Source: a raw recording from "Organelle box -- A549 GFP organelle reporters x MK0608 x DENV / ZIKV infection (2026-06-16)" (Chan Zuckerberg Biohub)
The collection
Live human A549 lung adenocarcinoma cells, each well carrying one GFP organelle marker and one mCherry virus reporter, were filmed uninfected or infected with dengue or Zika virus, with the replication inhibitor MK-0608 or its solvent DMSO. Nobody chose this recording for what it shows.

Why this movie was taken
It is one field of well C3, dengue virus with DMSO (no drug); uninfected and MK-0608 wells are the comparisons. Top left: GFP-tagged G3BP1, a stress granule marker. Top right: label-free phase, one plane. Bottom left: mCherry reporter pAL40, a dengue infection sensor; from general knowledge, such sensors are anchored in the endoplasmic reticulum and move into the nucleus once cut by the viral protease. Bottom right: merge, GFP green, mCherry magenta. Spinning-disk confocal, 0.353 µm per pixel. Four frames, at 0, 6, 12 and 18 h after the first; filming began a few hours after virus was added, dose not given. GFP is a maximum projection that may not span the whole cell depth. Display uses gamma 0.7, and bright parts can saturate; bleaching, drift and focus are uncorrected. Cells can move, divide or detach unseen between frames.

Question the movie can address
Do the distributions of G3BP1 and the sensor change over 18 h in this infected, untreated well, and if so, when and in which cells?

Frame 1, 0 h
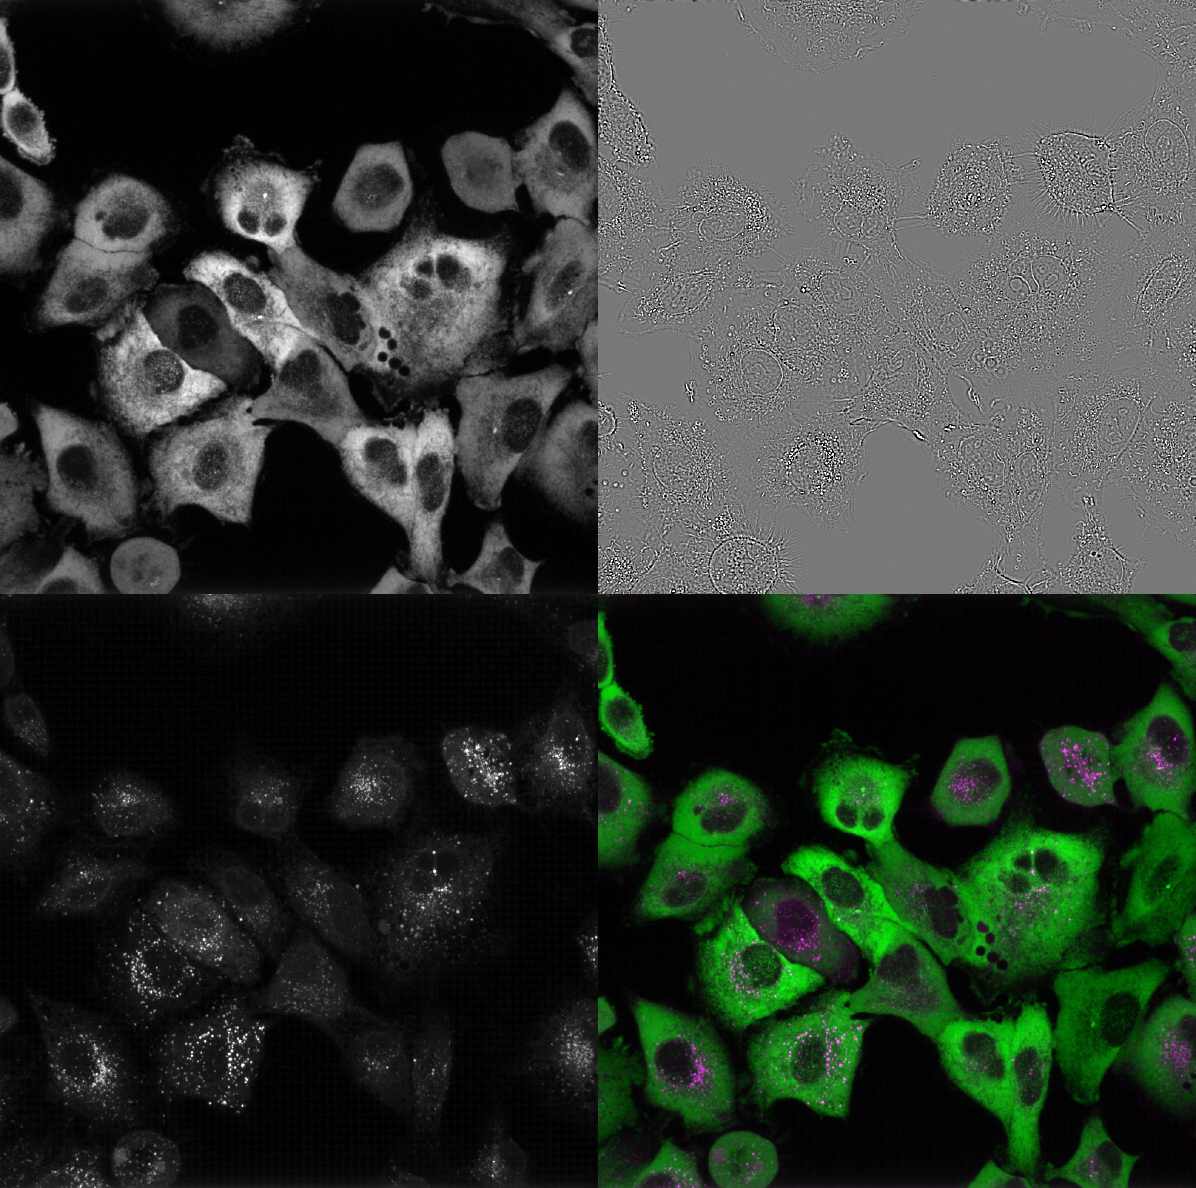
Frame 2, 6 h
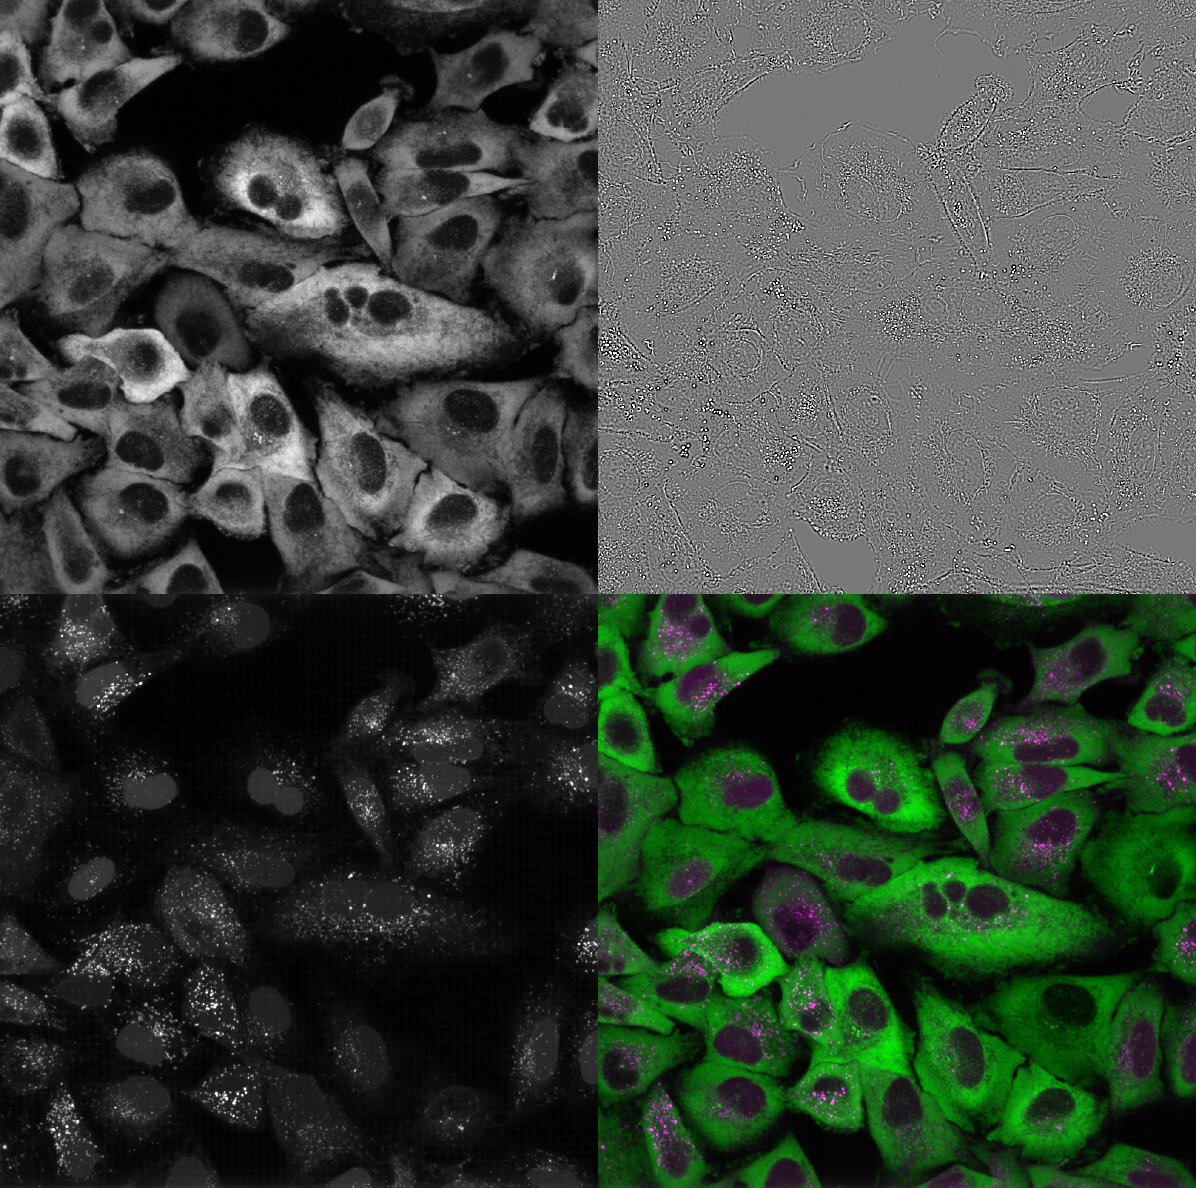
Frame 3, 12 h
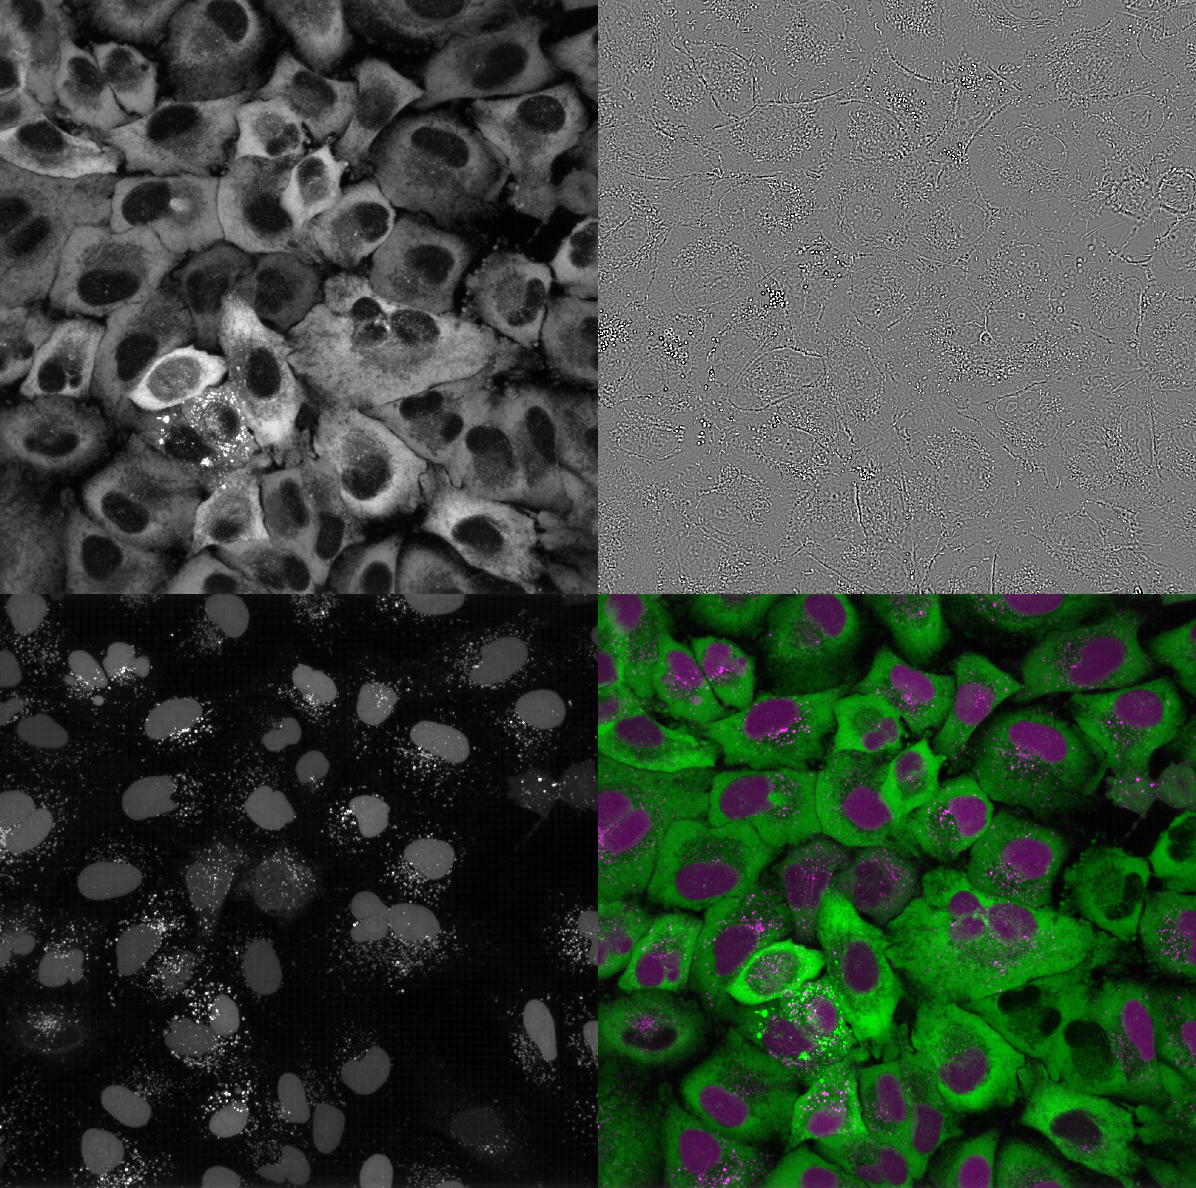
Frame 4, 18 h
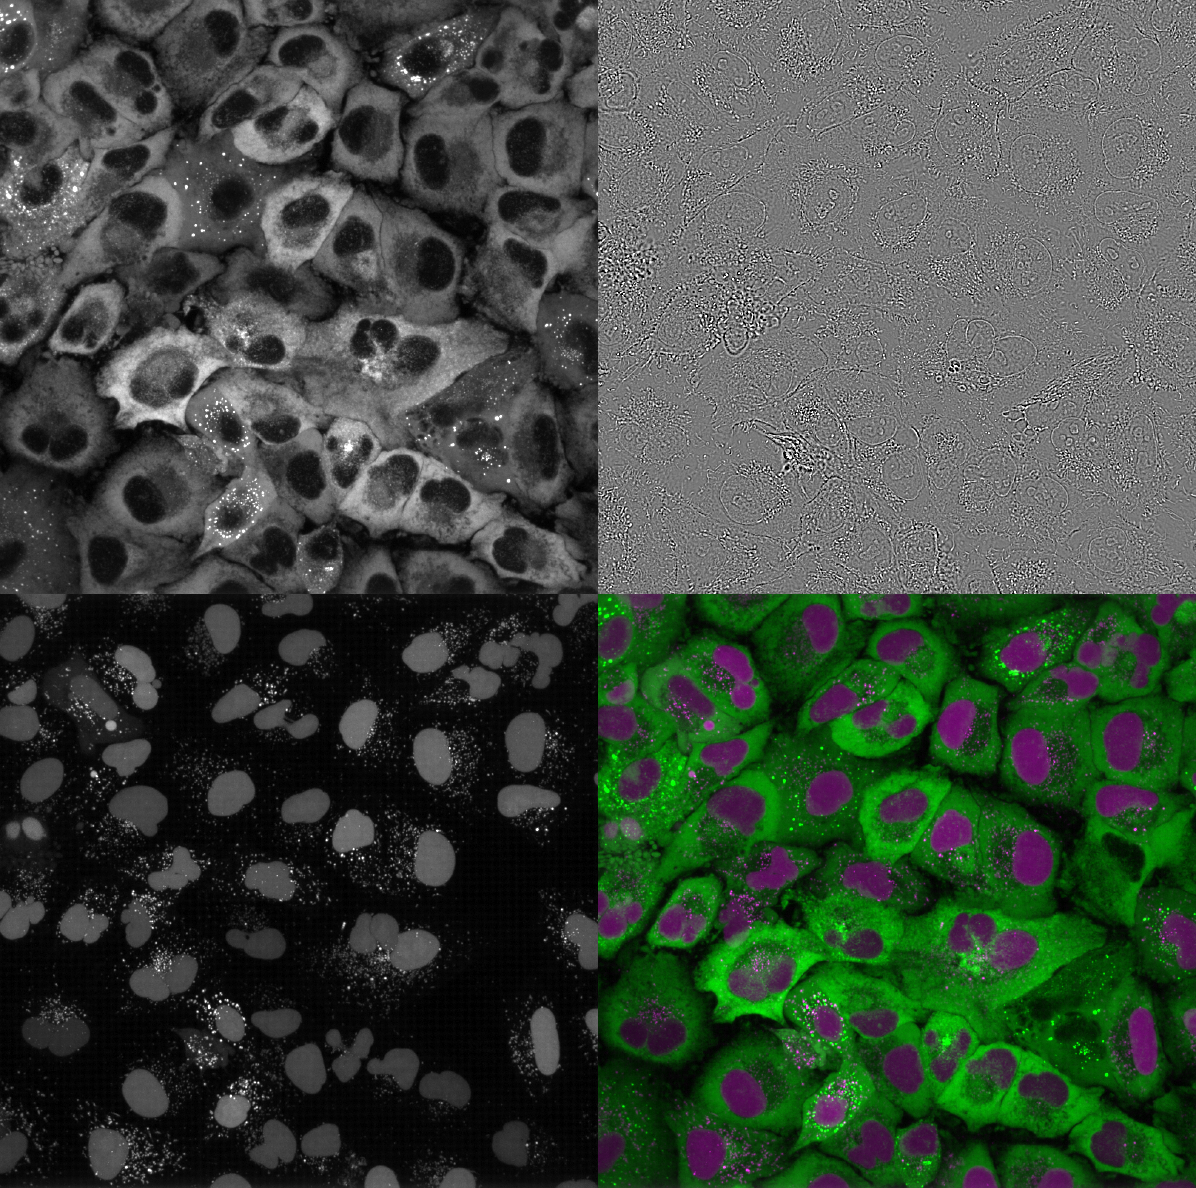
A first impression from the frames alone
G3BP1 condenses abruptly and late, in only a minority of protease-positive cells. Many bright G3BP1 foci are seen in one patch at 12 h and in roughly ten cells at 18 h, while nuclei are already sensor-filled in most cells by 12 h. Cells with similarly filled nuclei keep G3BP1 dispersed, so viral protease activity alone does not predict condensation. Dengue is reported to repress host translation initiation while blocking stress granules, so these cells may be ones in which suppression fails after a delay. They may also differ in dsRNA sensing, or simply be dying. At the lower edge of the 12 h patch, one cell with a filled nucleus and dispersed G3BP1 seems to gain dense foci by 18 h, which suggests an order of hours, but the match is uncertain.

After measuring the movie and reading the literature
Few cells in dengue well clump G3BP1
In three fields of one dengue-infected well, the RNA-binding protein G3BP1 was gathered into bright dots around 18 of 171 sensor-bearing nuclei 18 hours into filming (11 of 56, 6 of 67 and 1 of 48), compared with 4 of 107 in two fields of a replication-blocker well and 0 of 61 in one uninfected field; what the dots are and what causes them is untested.

The tests that would say what these dots are, stains for RNA and initiation factors, RNase L or PKR knockouts, replicate wells and imaging every 10-20 min, cannot be run on these movies. What follows is a count, with the cause left open.

G3BP1 is normally spread through the cytoplasm and gathers into granules when translation stalls or double-stranded RNA is sensed. In the main field clusters of compact foci go 0, 0, 1, 8 at 0, 6, 12 and 18 h, matching the 12 h patch and about ten cells at 18 h seen by eye. At 18 h, 18 of 171 sensor-bearing nuclei in three fields of this well have foci: 11/56, 6/67 and 1/48. Two MK-0608 fields give 4/107 and one uninfected field 0/61. The third dengue field does not exceed the drug fields by this count, although its cluster count does (4 against 1). One uninfected edge cell has foci by eye at 6 h. There is one well per condition.

Nuclear sensor signal is well above uninfected levels by 12 h (0.158 against 0.095), while most nuclei lack foci. At 18 h, foci and foci-free nuclei did not differ detectably in sensor (p=0.69), diffuse G3BP1 (p=0.92) or area (p=0.63); 18 nuclei cannot exclude a modest difference. The first reader's 'protease-positive' needs narrowing: 4-5 of about 25 hand-listed foci cells have no visible reporter, including the large one right of the giant, and the automatic filled test also passes most uninfected nuclei. MK-0608 fields still show nuclear sensor, so the drug comparison does not isolate replication cleanly.

Could processing make this? The maximum projection can stack cells, misassign foci to nuclei and hide foci outside its depth; gamma and saturation distort brightness. The same processing and fixed contrast apply to the controls, so it is unlikely to create the late rise, but it can change counts. Bleed-through is unlikely because some foci cells have no mCherry; the red-shift test is biased by nuclei and counts little. The 6 h gap can turn brief foci in many cells into a minority, and makes 'abruptly' untestable.

I infer replication-associated RNA-protein condensates. Whether they are stress granules, RNase L bodies as described in A549 (PMC7008361), or a response of damaged cells is undecided. The nearest opened paper, PMC5225315, finds no granules in dengue-infected Huh7 and recounts rare oscillating ones. What is left as new is the same-cell comparison with a live protease sensor, in one A549 well.

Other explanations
1) Short-lived or oscillating granules in many cells, sampled as a minority. For: few sporadically oscillating granules in dengue-infected Huh7 are recounted in PMC5225315. Needs finer time sampling; cannot be run. About 30%, compatible with the main explanation. 2) Well effect, crowding, medium or light stress. For: one well per arm; foci in reporter-silent cells and an uninfected edge cell; C3 is slightly more confluent (empty fraction 0.12-0.13 at 18 h vs 0.14-0.16 with drug, 0.17 uninfected). Against: the difference in confluence is small. About 20%. 3) Dying cells. For: some foci cells are small or lie beside blebbed debris. Against: most look spread; nuclear area does not differ (p=0.63), but detached or fragmented nuclei are not sampled. About 10%. 4) Bleed-through or sensor aggregates. Against: several foci cells have no mCherry. The shifted-mask test (red 0.033 under foci vs 0.053 shifted, C3_8 18 h) is biased because shifted positions can land in bright nuclei, and at 6 h it went the other way (0.072 vs 0.063). Two foci cells in C3_8 also have unusually bright red puncta, some intermingled with green, so partial overlap there is not excluded. Under 5% as the general cause. 5) High GFP-G3BP1 expression. Against: pooled diffuse GFP equal (p=0.92); but the 2 foci nuclei in C3_8 at 12 h are brighter than the rest (0.313 vs 0.199). Under 5% as the general cause.

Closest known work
Nearest, opened: PMC5225315. Same: dengue-infected cells mostly do not form granules; it recounts few sporadically oscillating granules in dengue-infected Huh7, and SG-marker foci in about 55% of Zika-infected Huh7. Differs: Huh7, fixed eIF3B staining, none detected with dengue in that study, no protease sensor. Left as new: G3BP1 foci in a minority of live A549 cells in a dengue well, set beside a protease sensor in the same cells. PMC7008361 (opened, passages): in A549, poly(I:C) makes small round G3BP1-positive RNase L bodies and blocks canonical granules; same cell line and marker protein, no dengue in the passages read. PMC8177694 (opened, passages): RNase L effects in dengue and influenza, heterogeneous between cells; no G3BP1 foci in the passages read. Openings only, not opened: PMC9640912 (protease-cleaved live dengue reporter), PMC6613768, PMC10830107, PMC8857493 (flavivirus control of stress granules or G3BP1 condensation). PMC3873964 (oscillating granules): tried, not available.

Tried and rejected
A top-hat focus count was dominated by texture and large blobs and was replaced by a compact-focus and cluster detector, which misses large juxtanuclear masses and some edge or sparse cells. One per-nucleus run returned nothing and was redone. Its filled test passes most uninfected nuclei and is not used to call infection; its nuclei are split by watershed, so lobed or multinucleate cells may count more than once and the p values treat nuclei as independent. One foci-positive nucleus in C3_1 at 6 h (cytoplasmic GFP 0.011) is probably a gap-edge false positive. GFP-dark nucleus detection to count reporter-silent cells marked many cell junctions and was discarded, so the rate of silence among foci-free cells is unknown. More sensor or less diffuse G3BP1 in foci cells: not found when pooled; in C3_8 alone at 18 h nuclear red was somewhat higher with foci (0.208 vs 0.181), in C3_3 lower (0.143 vs 0.161), in C3_1 one nucleus (0.233 vs 0.174). The red-at-foci test is now treated as weak. An earlier lean to RNase L bodies and the wording 'all-or-none' were dropped as unmeasured.

